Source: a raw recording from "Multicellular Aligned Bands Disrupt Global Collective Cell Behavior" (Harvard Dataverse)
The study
The authors confine primary pig aortic valve interstitial cells to small circular collagen islands, microcontact-printed on soft polyacrylamide gels, and study collective cell behaviour there. Other experiments in the archive include time-lapses and calcium depletion with EDTA.

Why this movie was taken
It is one of a series of untreated islands imaged about daily, following islands in standard medium (DMEM, 10% FBS) over culture days 1-4. The cell type is inferred from the paper. The island is nominally 400 µm across, on a gel of about 20 kPa. Single panel, grey: 10x phase contrast, about 1 µm per pixel (inferred); no fluorescent marker is shown. Four frames, at 0.0, 27.4, 50.8 and 80.1 h; day 1 is about 24 h after seeding. Per the paper, medium was changed every 48 h and a caspase dye (not shown) was added before imaging. The island was relocated and cropped each day, so focus, contrast and position vary; single cells cannot be followed between frames. Background was evened out and one fixed contrast applied; any black margin is outside the camera field.

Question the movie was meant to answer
How, if at all, do the cells' number, shape and arrangement on a confined circular island change over days in culture?

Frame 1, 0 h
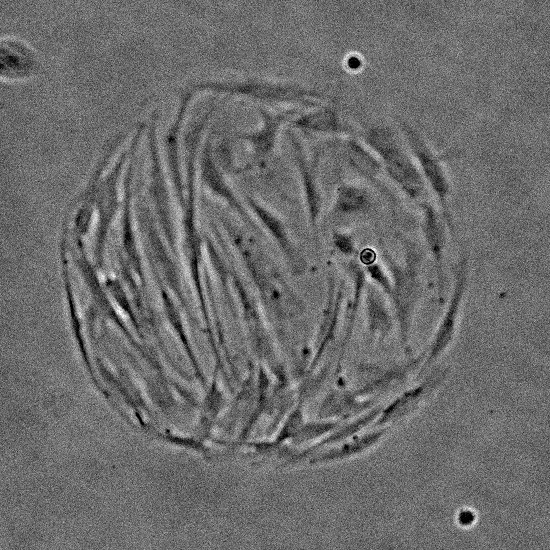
Aortic valve interstitial cells are the valve's fibroblast-like cells. They maintain its collagen matrix and, in culture on stiff substrates or with serum, can become contractile myofibroblasts. Here they grip printed collagen through integrins and pull on it with actomyosin. The surrounding bare polyacrylamide offers little to adhere to, so the collagen disc sets the tissue's outline, and tension passed between neighbours must be balanced by the gel, mostly near the rim. With serum present, the cells can also divide inside this fixed area. The series asks whether number, shape and arrangement change as crowding and tension develop.

About a day after seeding, the cells have already spread into a nearly continuous, probably mostly single-layered sheet. In one half, long spindle cells lie side by side in a shared direction, as contact guidance between elongated neighbours would produce. At the rim, thin cells bend along the boundary, where they have no adhesive ground ahead. The other half is less ordered, with flatter, broader cells and weak borders, so alignment is regional. One edge runs straight rather than curved, perhaps a taut cell bridging adhesions. The few compact, round bodies could be dead cells or debris; phase contrast alone cannot show contractility or myofibroblast state.

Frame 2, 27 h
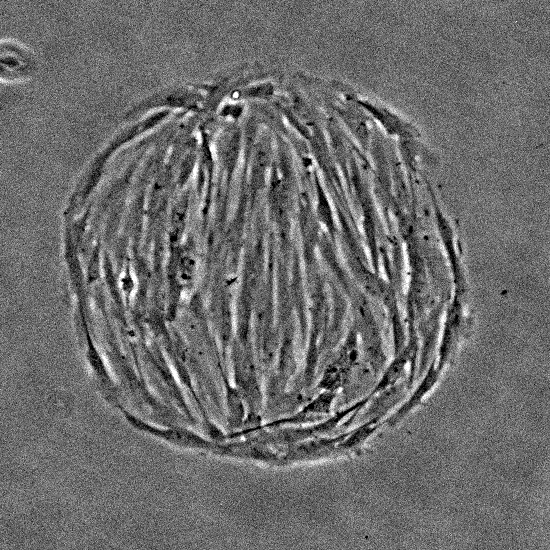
The cells have filled in the loosely packed half and brought nearly the whole island onto one axis. Where broad, flat cells with weak borders lay a day ago, slender cells now run side by side, and the spacing of cell borders there has fallen from about 40 to 22 µm. In the half that was already aligned the spacing stays near 25 µm, so those cells did not narrow. The outline has barely grown. Division in serum is the likeliest source of the added cells, although no mitosis is caught and thin cells may simply have become visible.

The aligned half did not just impose its old direction: its own axis turned by about 20°, so that the cells now run pole to pole. The long axes converge toward two opposite ends, while rim cells form a thicker circumferential band. Spindle cells confined to small discs elsewhere settle the same way, with two half-turn defects in their alignment (reviewed in PMC8767198), because the edge bends cells that the interior would keep straight. The formerly straight edge is now rounded and filled by cells, so that span was temporary.

A bright-haloed body sits at one pole and a granular patch near the other; a few more lie along one flank. They could be dying cells or debris, but the sheet remains continuous. Greater tension along the shared axis is plausible but unmeasured.

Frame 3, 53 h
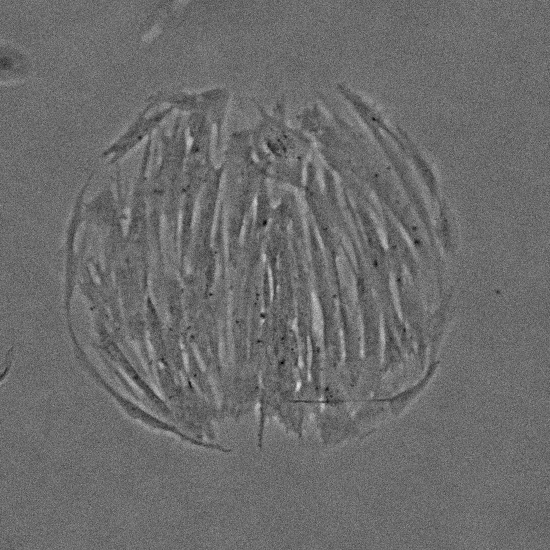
The aligned interior has held for another day, but the sheet has lost ground at both ends of its shared axis. The continuous rim band at those two poles is broken. Ragged, pointed cell ends now stop up to about 40 µm short of the former boundary, with bare-looking gaps between them, while curved rim cells persist along the flanks. Through its middle the sheet is about a tenth shorter along the axis, yet almost as wide across it. Low contrast could hide very thin cells here, but the jagged margins argue for real retraction. Three sister islands imaged at about the same time also show open margins where their long axes meet the rim, so the weak place is probably set by the alignment.

Cells pulling in parallel probably concentrate their load at those ends, and adhesions there may have given way. Dense 3T3 fibroblast sheets peel from their edges, even after a change of medium, and contract most along their alignment (PMC13274700), so a medium change could have contributed. Neither the force nor the cause is measured here. The dark, thin strand that curved along the inner side of the rim band at one pole a day ago probably survives as the straight process now crossing the aligned cells there; still joined to one flank, it looks taut now that the band beside it has broken. Cell spacing across the axis is unchanged at about 23 µm, so crowding has not visibly progressed and any division may be offset by loss or layering.

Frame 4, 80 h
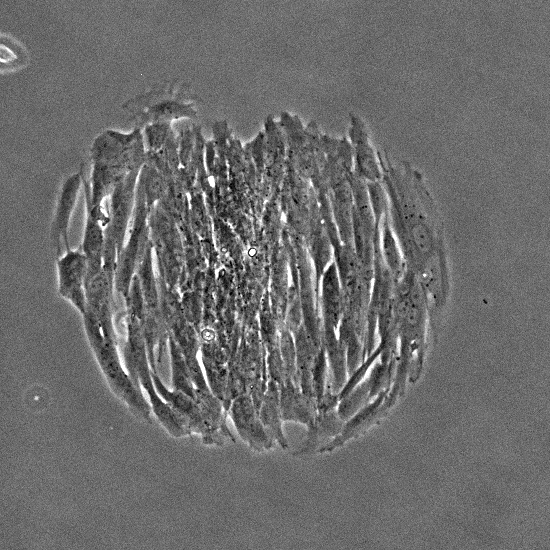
The sheet keeps its shared axis into a third day, but its two poles have diverged. At the pole where a thin process crossed the cells, broad cell ends again fill most of the rounded boundary, leaving a small rounded pocket open. The process no longer crosses them; a shorter, oblique strand at the neighbouring flank may be what remains of it. The gap there was therefore either repairable or partly thin cells hidden by the earlier low contrast.

At the opposite pole, the loss has widened from a gap of about 100 µm to a blunt, serrated front more than 200 µm across, including rim segments that were still intact a day ago. One fringed, spread cell or remnant lies beyond it, suggesting collagen remains there and that the cells pulled back, probably where tension outmatched adhesion. The cells behind this front no longer fan in toward the pole but run nearly parallel, as expected once the rim stops bending them.

The middle has become dark and granular, with borders less ordered than at the flanks under the same contrast. Thicker or overlapping cells would explain this, but cell spacing across the axis remains about 23 µm, so further division is not shown. Toward the flanks, slit-like gaps separate aligned neighbours, and at one flank very flat cells with visible nuclei still reach the edge. The few round, refractile bodies could be vacuoles, dying cells or debris. Overall, alignment has outlasted changes at the margin; neither cell number nor force is measured.

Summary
Valve interstitial cells grip a collagen disc, pull on it with actomyosin and transmit tension to their neighbours, while the non-adhesive gel around them fixes the tissue's outline. At 0 h, about a day after seeding, the cells form a nearly continuous sheet, with spindle cells aligned in one half and broad cells in the other. By 27 h slender cells have filled the loose half, the axis has turned and now spans almost the whole island, and a circumferential rim band encloses it. Cell addition, steric contact between elongated cells and the bending edge probably drove this. At 51 h the alignment persists, but the rim band is broken at both poles of the axis and cell ends stop up to about 40 µm short of the former boundary. At 80 h one pole is largely refilled, while the other has failed more widely and ends in a serrated front. The centre is dark and granular, and slits separate cells toward the flanks. Retraction under contractile load would explain the polar losses, but force was not measured.

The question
The movie answers this partly. Arrangement changes clearly: regional alignment at 0 h becomes island-wide by 27 h and tightens through 80 h (orientation order about 0.77, 0.87, 0.92 and 0.95, where 1 is perfect alignment), while the margin opens at the poles by 51 h and recovers at only one by 80 h. Shape also changes, from a mix of broad and spindle cells to mostly slender ones by 27 h, although broader cell ends reappear near the margin at 80 h. Cell number remains unresolved. Border spacing across the axis falls from about 28 to 22 µm by 27 h, entirely in the half that began with broad cells, then stays near 23 µm. That suggests early growth, but there is no nuclear marker, no division is caught, layering would be missed and contrast varies. Three sister islands also gain order through 51 h and show open margins where the axis meets the rim, so this much is not peculiar to one island. Their 80 h outcomes differ: one is largely refilled, one deeply retracted and one out of focus with torn edges. Daily imaging cannot establish causes.

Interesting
1. The sheet fails at the poles of its axis while the flanks largely keep their edge: through the middle it shortens by about 12% along the axis from 27 to 80 h but only about 2% across it. Aligned contraction may concentrate load where cell ends meet the rim. The location is fairly certain, the cause is not. The four islands open at about the same time, so a shared trigger such as a medium change is possible. Traction microscopy with hourly imaging, with and without blebbistatin, would test it.

2. The refilled pole does not rebuild its full circumferential band: at 80 h many cells meet the edge end-on. On rigid circles, one rat fibroblast line also turns its boundary cells from circumferential to radial between 24 and 48 h, and needs contractility and cell-cell adhesion to do so, whereas 3T3 cells stay circumferential (PMC8478414). Here the switch is confined to the poles, so tension along the axis may be responsible. I am moderately sure of the pattern, less so of its meaning. Actin and paxillin staining at both poles, plus live nuclear tracking, would show which cells refill the gap and how they anchor.

3. The centre is granular and poorly bordered at 80 h, more so than the flanks in the same frame, so contrast alone does not explain it. This could mean overlapping layers, vacuolated or stressed cells, or deposited matrix. Which of these applies is unknown. Confocal stacks with nuclear, collagen and caspase labels would separate them.

